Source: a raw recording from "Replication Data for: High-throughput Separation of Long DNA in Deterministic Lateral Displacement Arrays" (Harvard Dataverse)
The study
The authors pump purified, stained DNA of different lengths through arrays of micrometre-sized pillars, which sort objects by size, and vary pressure, concentration and device. There are no cells or enzymes; transport is passive.

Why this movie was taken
It is one of a set recording a mixture of phage T4 DNA (166 kbp, 8 µg/mL) and phage lambda DNA (48.5 kbp, 24 µg/mL) at the array inlet and outlet at several pressures, to measure where the DNA lies across the channel. This one is the inlet at 200 mbar (mean speed in the gaps about 1,400 µm/s), in 1x TE buffer with Pluronic. Grey is widefield fluorescence of YOYO-1-stained T4 DNA; lambda DNA was filmed separately and pillars are unstained. Sample enters along one side, beside DNA-free buffer; flow is inferred to run bottom to top. 10x, 1.6 µm/pixel, pillar pitch about 18 µm; 148 consecutive frames, 101.7 ms apart (14.96 s), 100 ms exposure. DNA crosses several pillar pitches per frame, so it is motion-blurred and apparent pattern motion may be aliased. Flow start time is unknown; no averaging over time.

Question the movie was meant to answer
How is the T4 DNA distributed across the array inlet at this pressure, and does that distribution change during the recording?

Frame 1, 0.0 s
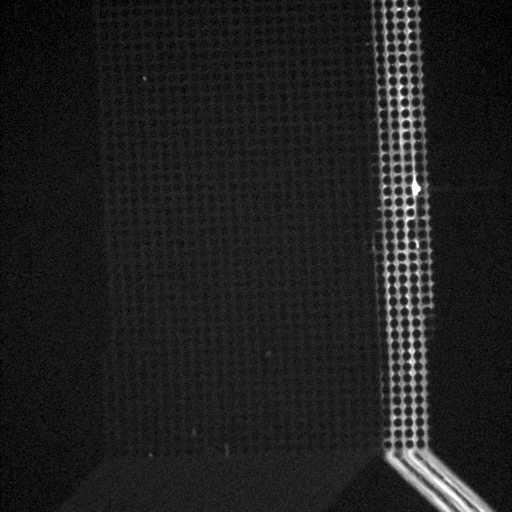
The system is a solution of purified phage T4 DNA, mixed with unseen lambda DNA, being pumped through a pillar array. At rest, each 166 kbp molecule is a soft, micrometre-scale random coil. Flow through the gaps shears and stretches it, while entropic elasticity pulls it back. In deterministic lateral displacement, small objects follow the streamlines around pillars, whereas objects above a critical size are bumped sideways at each row. Long DNA is harder to predict because its effective size changes as it deforms. The mixture is probably below the concentration at which resting coils overlap: in related arrays, 400 µg/mL of lambda DNA was about four times overlap [PMC10893274]. The experiment asks where T4 DNA lies across the inlet at 200 mbar, and whether that is steady.

YOYO-1 places nearly all T4 DNA in a band about four pillar columns wide, continuous with the oblique sample channel, while the buffer lanes hold only sparse specks and a faint trace in the lane next to the band. The sample is therefore still confined to its side. Within the band, DNA is uneven: bright lanes alternate with dimmer ones, already striped before the first pillars. One intense, compact deposit sits in a gap with a thin tail pointing downstream. Freely carried DNA would smear over several pitches during the exposure, so this is probably a DNA tangle or aggregate caught on a pillar.

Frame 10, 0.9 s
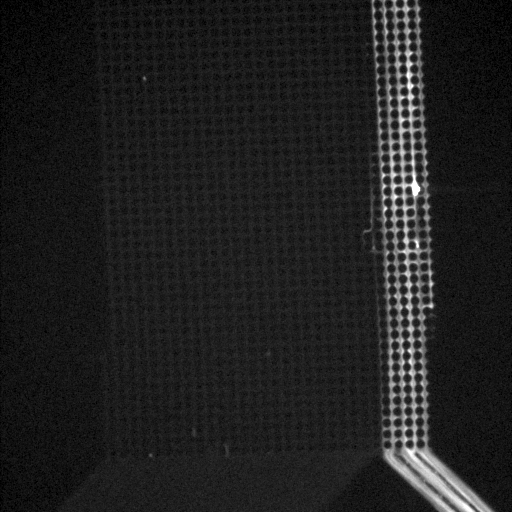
The T4 DNA in view should have been replaced about once over this interval, since DNA needs a little under a second to cross the imaged length. Yet the band keeps its width and side, so the confinement reflects steady through-flow. Lane brightness within the band fluctuates without a trend, as expected from unevenly loaded sample.

The compact deposit and a smaller one upstream stay put, confirming that they are held against the flow. Just upstream of the larger one, DNA repeatedly takes sideways paths between lanes, probably detouring around a partly blocked gap. The specks in the buffer lanes also stay fixed, so they are stuck material, not DNA crossing over.

At the buffer-side edge, a thin stream of DNA steps out about two columns, rounds a few pillars and turns back. It fades, then returns at the same place. That suggests intermittent DNA following a local flow disturbance, from an unseen obstruction or possibly elastic stress in stretched DNA; these frames cannot separate the two.

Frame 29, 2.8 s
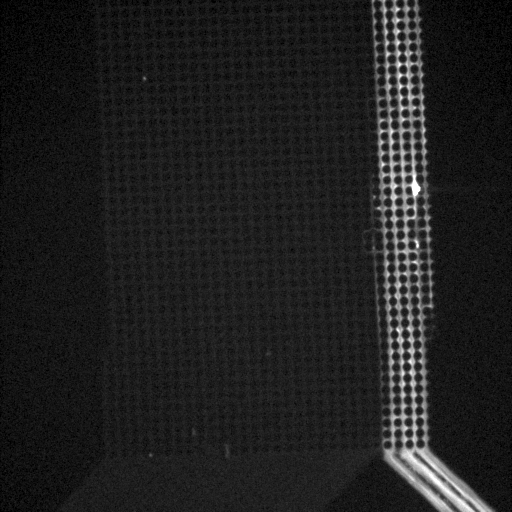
The T4 DNA supply and its confinement stay steady: over roughly two more seconds, enough to renew the imaged DNA about twice, the band keeps its width, its side and its lanes, which are still striped at the inlet. Lane brightness keeps flickering without a trend, so the distribution has not measurably shifted.

The buffer-side detour weakens and strengthens but retraces the same turns around the same pillars, and sideways links upstream of the large deposit also recur. This repetition favours a fixed local disturbance, such as an unseen obstruction, with varying DNA supply making the path visible or faint. Elastic stress could still contribute, especially if pinned to that spot. Farther downstream, faint DNA intermittently enters the lane just outside the band, but it does not build into lasting spread.

Both deposits stay anchored without obvious growth, so any further capture of passing DNA is too slow to see here.

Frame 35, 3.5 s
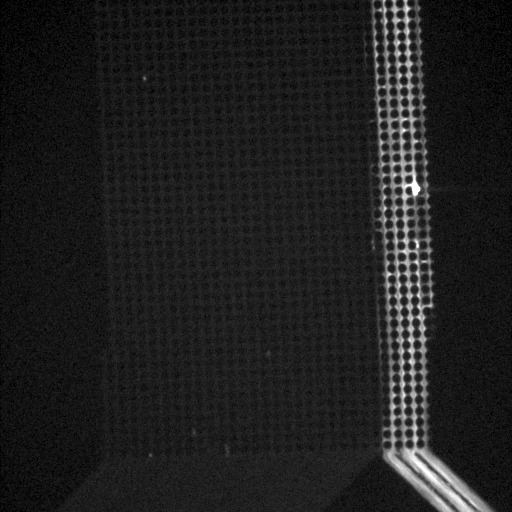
The T4 DNA stream stays confined and its supply steady, so the inlet distribution has not shifted. What varies is small amounts of DNA at the band's buffer-side margin. The detour there is clearest near 3.0 s, fades, partly returns near 3.4 s, and is almost empty by 3.5 s. This happens without any change in band width, which fits uneven DNA supply along a fixed path.

A small spot remains beside the detour even when it empties, so the obstruction I called unseen may be this stuck speck, perhaps trapped DNA. Farther downstream, faint DNA again enters the lane just outside the band in broken patches. Some may have come through the detour, but the motion blur prevents tracing it.

On the opposite margin, DNA keeps making one sideways step at the same row. That persistence suggests local geometry or a fixed obstruction rather than spontaneous fluctuation. Both deposits hold without obvious growth.

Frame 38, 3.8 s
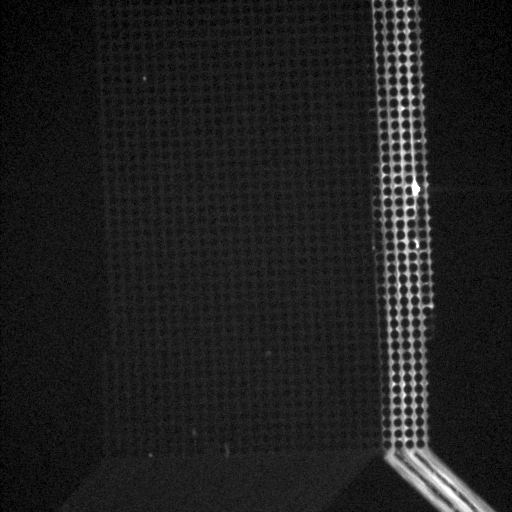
The T4 DNA stream stays steady through this interval. The band keeps its width, its side and its striped lanes, although 0.3 s is too short for the DNA beside the pillars to be replaced completely. Lane brightness only flickers, including in the sample channel just before the array, so at least some of the unevenness arrives with the sample.

The buffer-side detour stays nearly empty. A faint sideways spur appears once beside the stuck speck, at about 3.7 s, and is gone by 3.8 s. This is weak support for the speck steering occasional DNA, and nothing spreads farther into the buffer lanes.

On the opposite margin, DNA still steps outward at the same row. The pillar columns lean relative to that edge, and this is where the tilted array gains a column beside the wall. DNA steps out at the same row in recordings at other pressures and with lambda DNA, so the step is a device feature rather than T4 behaviour.

Both deposits remain anchored without clear growth.

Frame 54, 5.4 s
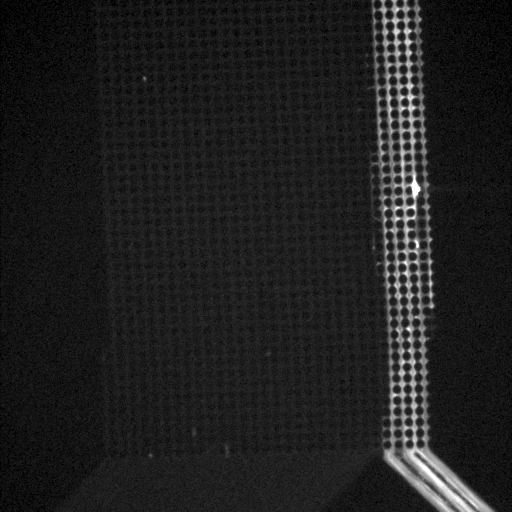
The T4 DNA stream remains confined and steadily supplied. Its main lanes, width and side persist although the DNA in view has been replaced more than once, so there is still no sustained shift in the inlet distribution.

The most variable part is the faint lane just outside the band on the buffer side, which until about 5.0 s has held some DNA in nearly every frame. DNA traces it from near the inlet at 3.8 s, shows most clearly around 4.6 s, and has nearly vacated its upstream half by 5.4 s. Broken patches still fill that lane farther downstream, beside and beyond the large deposit. Some of this DNA therefore probably crosses from the band partway along rather than arriving in the outer lane from the inlet, although the blur hides individual crossings. A brief spur at the stuck speck at 4.6 s again suggests local steering.

The dim gaps between streams in the sample channel flicker slightly in width but stay in place, which suggests a fixed cause upstream with some unevenness in loading on top. Both deposits and the opposite-margin step stay fixed, without clear growth.

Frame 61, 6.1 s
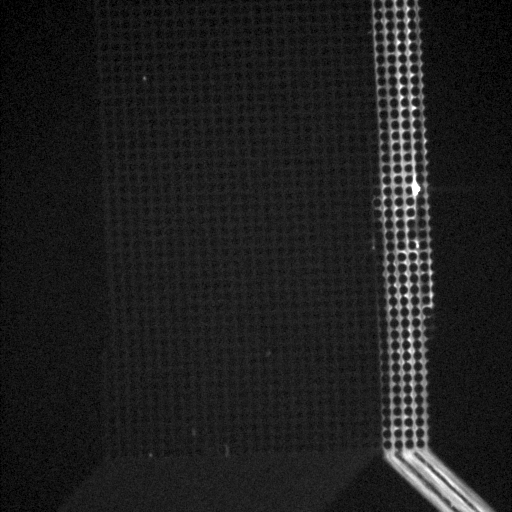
The T4 DNA stream stays confined to the same side, with the same width and lanes, so its main part shows no shift. The change is again in the faint lane just outside the band on the buffer side, where supply has become intermittent. DNA occupies only its first few rows at 5.4 s. A pulse then runs down the lane and reaches the stuck speck at 5.8-5.9 s, leaving most of the lane behind it empty, and a second pulse follows from the inlet at 6.0-6.1 s. DNA therefore enters this lane at the inlet in pulses, probably as the sample-buffer boundary wavers or the sample arrives unevenly loaded. The first pulse advances a few rows per frame, about 0.6 mm/s. That is a plausible DNA speed, because the quoted mean applies to the narrow gaps and flow slows in the wider spaces between rows.

Inlet pulses could also supply some of the downstream patches, weakening my earlier preference for crossing partway along. Still, DNA turns aside at the stuck speck at 5.9 s and loops around a pillar farther downstream at 6.1 s, so local crossing remains likely. Both deposits stay anchored without clear growth.

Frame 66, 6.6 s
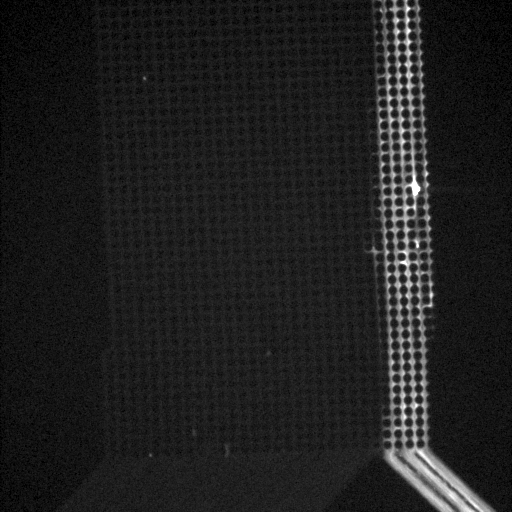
The T4 DNA stream stays confined, with its width, side and main lanes unchanged. The clearest change is a pulse in the faint lane just outside the band. DNA fills this lane from the inlet to the stuck speck by about 6.4-6.5 s. By 6.6 s the lane has largely emptied just beyond its first few rows, yet still holds DNA nearer the speck. This head-and-tail sequence strengthens the case for intermittent entry at the inlet, with the flow clearing the lane whenever supply lapses.

The sideways spur at the speck flickers from 6.2 s and is clear at 6.5-6.6 s, rounding a pillar into the buffer lanes as the lane beside it is supplied. The two explanations therefore probably combine: inlet pulses deliver DNA, and the obstruction diverts some of it. The loop farther downstream has faded, so none of this is lasting spread. Both deposits remain anchored without clear growth.

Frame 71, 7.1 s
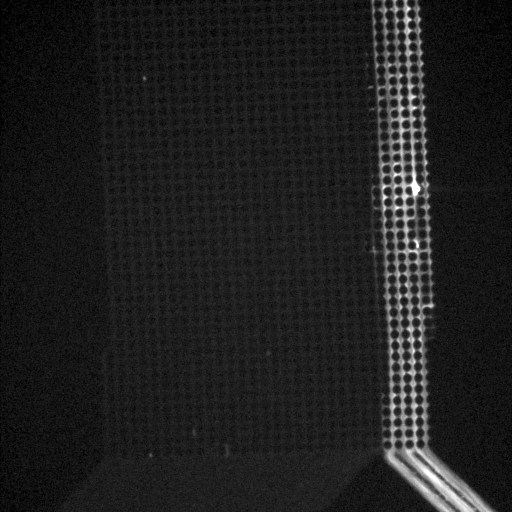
The bulk T4 DNA stream is unchanged in width and side, but the sideways DNA paths inside it appear to shift downstream. At 6.6 s, links between lanes are strongest just upstream of the smaller deposit; by 6.9 s they lie between the two deposits, and by 7.0-7.1 s DNA outlines pillars beside the large one. This is between one and two rows per frame, about 0.3 mm/s, slower than DNA running straight down a lane. A dense parcel of DNA curling around pillars through the slow spaces between rows would move like this, and the deposits would help by pushing DNA sideways. A travelling flow disturbance driven by elastic stress is also possible. It is less likely in so thin a solution: elastic waves in similar arrays were reported for DNA well above overlap concentration [PMC10893274].

At the buffer-side edge, the spur becomes a full loop around a pillar at 6.7 s, then fades as a patch appears in the outer lane beyond it and runs downstream past the large deposit at about 0.6 mm/s. The flow therefore probably carries away the DNA that took the loop. Both deposits remain anchored, and none of this becomes lasting spread.

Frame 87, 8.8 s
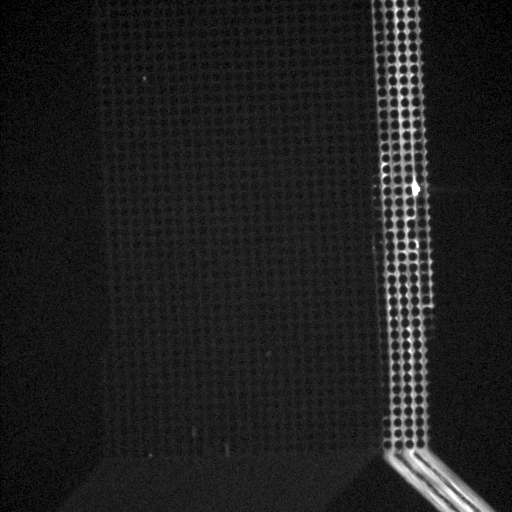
The T4 DNA supply stays steady in the main lanes: the band keeps its width and side through about 1.7 s, roughly two replacements of the DNA in view. Its faint buffer-side fringe is thinning, however. DNA still enters the lane just outside the band in most frames, but with about half the signal of the first five seconds, so less sample is straying outward.

DNA again takes a sideways step between the two deposits, visible at 7.9 s and again at 8.8 s, curling around pillars just upstream of the large one. Its return to the same stretch supports a local detour around the obstructed lane.

At the buffer-side edge, DNA loops around a pillar beside the stuck speck at 7.4 s, then leaves it by 7.6 s. The patches in the outer lane beyond the large deposit have cleared by 8.8 s, although faint DNA still lines this lane upstream. DNA that strays outward therefore does not accumulate, consistent with leakage that the flow carries away as its supply weakens. Both deposits stay anchored without clear growth.

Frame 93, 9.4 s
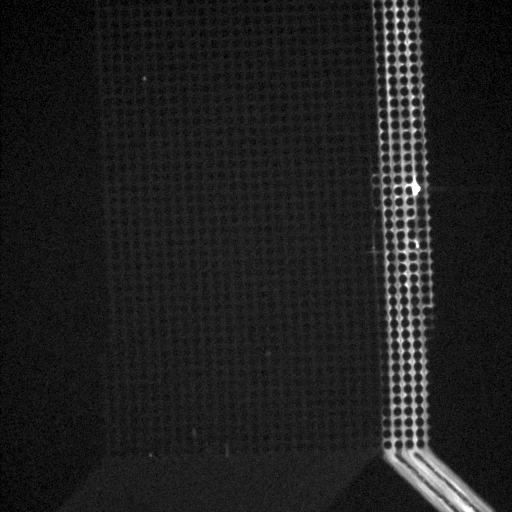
The T4 DNA stream keeps its width, side and main lanes. What changes is how DNA threads the pillars along the band's buffer-side margin. At 8.8-9.0 s DNA curls around several pillars in the edge lane just downstream of the large deposit. The curl seems to shift a row or two downstream, weakens at 9.1 s, and has given way to straight streams by 9.2 s. The DNA's route there is therefore temporary and needs no fixed obstruction at that spot. A parcel of DNA slowed in the spaces between pillars and then swept away would fit, as would a brief travelling disturbance of the flow; these frames do not separate them.

Meanwhile, faint DNA in the outer lane gathers into a loop around pillars beside the large deposit, clearest at 9.2-9.4 s, while a short spur returns at the stuck speck by 9.4 s. Fixed steering and passing parcels may thus both act at this edge, though little DNA now reaches the outer lane to show it. Both deposits stay anchored without clear growth.

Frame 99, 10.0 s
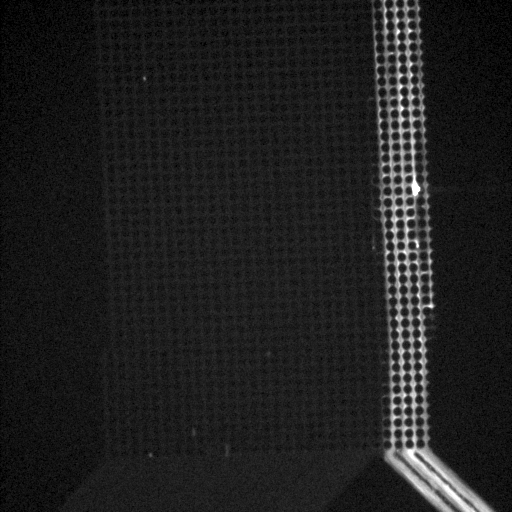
The T4 DNA stream keeps its width, side and main lanes. The clearest rearrangement is in the partly blocked lane between the two deposits. DNA there takes a bright zigzag across lanes at 9.5 s, hooks round a pillar about a row closer to the large deposit at 9.6 s, and runs straight up to that deposit at 9.7 s. By 9.8 s the bright path is gone, while sideways links reappear near the smaller deposit. This sequence resembles the one at 6.6-7.1 s. A dense parcel threading the detour and moving on explains it simply, because the obstructed lane refills from its neighbour beyond the smaller deposit. Elastic stress in stretched DNA remains a guess.

On the buffer side, the loop beside the large deposit clears by 9.5 s. The spur leaves the stuck speck, steps outward a row or two downstream, and vanishes by 9.6 s; only faint traces follow. Straying DNA therefore still does not accumulate, and its supply to the outer lane remains weaker than at the start. Both deposits stay anchored without clear growth.

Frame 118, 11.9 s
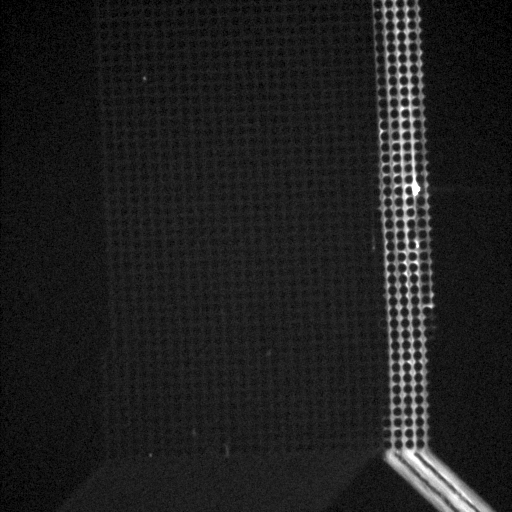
The main T4 DNA stream stays confined and steadily supplied, but its buffer-side fringe now dies away. One last distinct pulse enters the lane just outside the band at about 10.1 s and moves down it at roughly 0.35 mm/s, slower than earlier pulses, reaching the stuck speck at about 10.8 s. Faint DNA reappears beyond the speck at 11.3 s and creeps on about a row per frame, probably the same DNA delayed there. From about 11 s the lane upstream stays nearly empty through 11.9 s, apart from its first rows. The sample's outer margin has therefore drawn back from this lane, probably through a small shift in the balance between sample and buffer flow. The slow last DNA may have been riding close to the pillars.

Between the deposits, DNA again takes a bright sideways path near 11.3 s, which is gone by 11.6 s. By 11.9 s, links lie upstream of the smaller deposit, and DNA curls at the buffer-side edge downstream of the large one, where it did near 9 s. Such detours thus recur in the same stretches. Both deposits stay anchored without clear growth.

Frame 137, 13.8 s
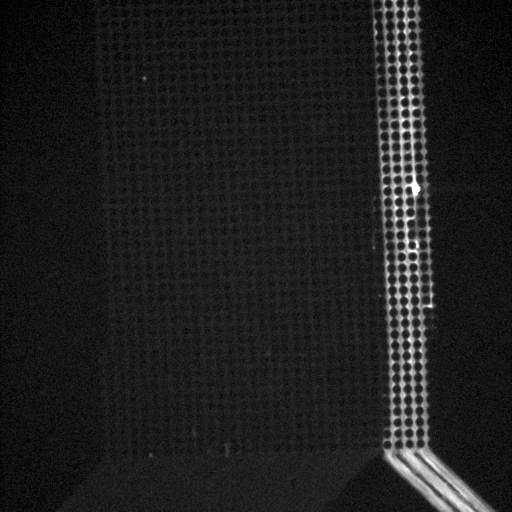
The T4 DNA stream keeps its side, width and main lanes. The notable event is a concentrated parcel that travels along the band's buffer-side edge. It arrives as a bright streak in the buffer-side stream of the sample channel by 12.7 s, turns the inner corner at 12.8 s, fills the first rows of the edge lane at 12.9 s, lies beside the deposits at 13.2-13.3 s and leaves the far end of the imaged array by about 13.6 s. It covers roughly 900 µm/s, below the quoted gap speed because flow slows in the wider spaces between rows, and it stays in its lane without spilling outward. Because it is already compact upstream, it is a dense clump or tangle of DNA delivered with the sample, not DNA released from the corner.

That speed shows that the sideways links move several times more slowly than DNA in a lane. They return between the deposits, changing shape through 13.8 s.

The outer lane stays nearly empty, apart from its entrance, one weak trace drifting from the inlet toward the stuck speck at 12.4-13.1 s and faint marks beyond the speck. The retreat of the sample's margin is therefore lasting. Both deposits remain anchored.

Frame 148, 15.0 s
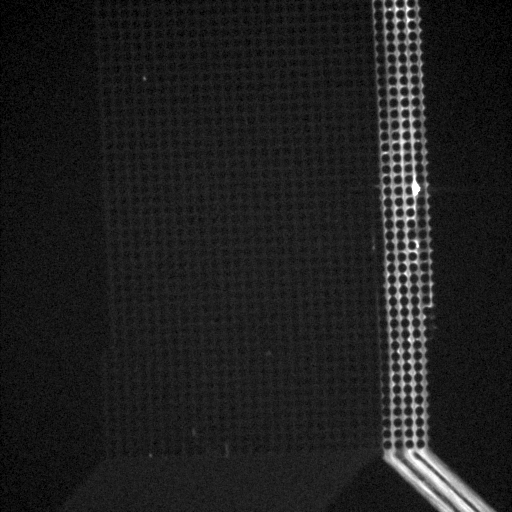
The T4 DNA stream ends the recording in the same main lanes, about four pillar columns wide and on the same side. Over 15 s, many times the transit time through the imaged array, the bulk of the inlet distribution does not shift. Its buffer-side fringe did change: the outer lane, supplied almost continuously at first, has held almost no DNA since about 11 s. The retreat is not permanent, because a new pulse enters that lane from about 14.6 s and lines it toward the stuck speck by 15.0 s. The sample-buffer boundary therefore appears to sit close to this lane, so that a slight wander fills or empties it.

Sideways links between the deposits keep reforming. At the band's buffer-side edge, DNA crosses between lanes level with the large deposit at 14.5 s, about a row downstream at 14.6 s, and some three rows downstream at 15.0 s. If this is one parcel, it moves far slower than DNA in the lanes, as it might in the sheltered spaces between pillars; separate detours remain possible, and elastic stress is only a guess.

Both deposits stay anchored without clear growth. How this T4 DNA is displaced, or separated from lambda DNA, would have to be read at the outlet.

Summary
Pressure drives T4 DNA through the pillar array. Flow stretches and reorients its flexible coils, and entropic elasticity pulls them back. From 0.0 to 15.0 s, YOYO-1 places nearly all of this DNA in a band about four pillar columns wide on the sample side. DNA crosses the imaged array in about 0.7-1.1 s (a dense clump at 12.9-13.6 s moves at roughly 900 µm/s), so a steady supply, not a static population, maintains the band. Its lanes flicker and are already striped in the sample channel.

The lane just outside the band does change. It carries faint DNA almost continuously until about 5 s, receives weaker, intermittent pulses until about 11 s, is nearly empty until 14.6 s, and is then supplied again. DNA in it makes spurs at a stuck speck (clear at 6.6 s) without accumulating. Between and near two anchored deposits, probably trapped DNA, sideways paths form and vanish (6.6-7.1, 9.5-9.8 and 14.5-15.0 s). The larger deposit does not grow measurably.

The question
The movie answers this clearly for the bulk of the DNA. T4 DNA occupies about four columns on the sample side; the total displayed signal in the band stays within a few percent, and the main lanes keep their places over 15 s. The distribution does change at its buffer-side fringe: the outer lane falls from about 3% of the displayed signal in the upstream half in the first 5 s to well under 1% at 11-14.6 s, before a late pulse. The band's centre moves away from the buffer by only about 2 µm, roughly a tenth of a pillar pitch.

The answer is only partial for exact amounts, because the display is not linear in brightness. A single 15 s recording cannot show whether the fringe drifts or slowly wanders, and T4 displacement by the array cannot be judged here.

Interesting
1. The fringe retreats while the bulk holds. The sample-buffer boundary probably lies close to the outer lane and wanders slightly; in the companion T4 recordings this lane is empty at 100 mbar and well filled at 1000 mbar. Confidence is high for the retreat, moderate for the cause. Record for minutes while logging sample and buffer flow rates, with a small dye as a reference.

2. Sideways DNA paths recur near the deposits, brightest in the rows just upstream of them, as expected for obstruction detours. Some seem to move downstream one or two rows per frame (6.6-7.1 s), but link brightness passes from row to row at about this rate elsewhere in the band too, so slow carriage between pillars is the simplest reading. Elastic waves in similar arrays were seen with DNA at about four times overlap concentration [PMC10893274], far more than here. Confidence is high for detours, low for elasticity. Film faster with short exposures, and use a deposit-free device.

3. The T4 stream is striped before meeting these pillars. Two dark stripes stay in place here and also appear in the 100 and 1000 mbar T4 recordings and in the lambda recording, so fixed upstream structures probably leave DNA-poor wakes. Confidence is high for the stripes, moderate for their cause. Image upstream.

4. Deposits stay anchored, and spurs recur beside the stuck speck when its lane is supplied. In the lambda recording at 100 mbar, bright strands lie at the smaller deposit and at the speck, which suggests trapped DNA that includes lambda. Confidence is high for anchoring, moderate for steering and composition. Treat with DNase, then see whether the deposits and detours disappear.

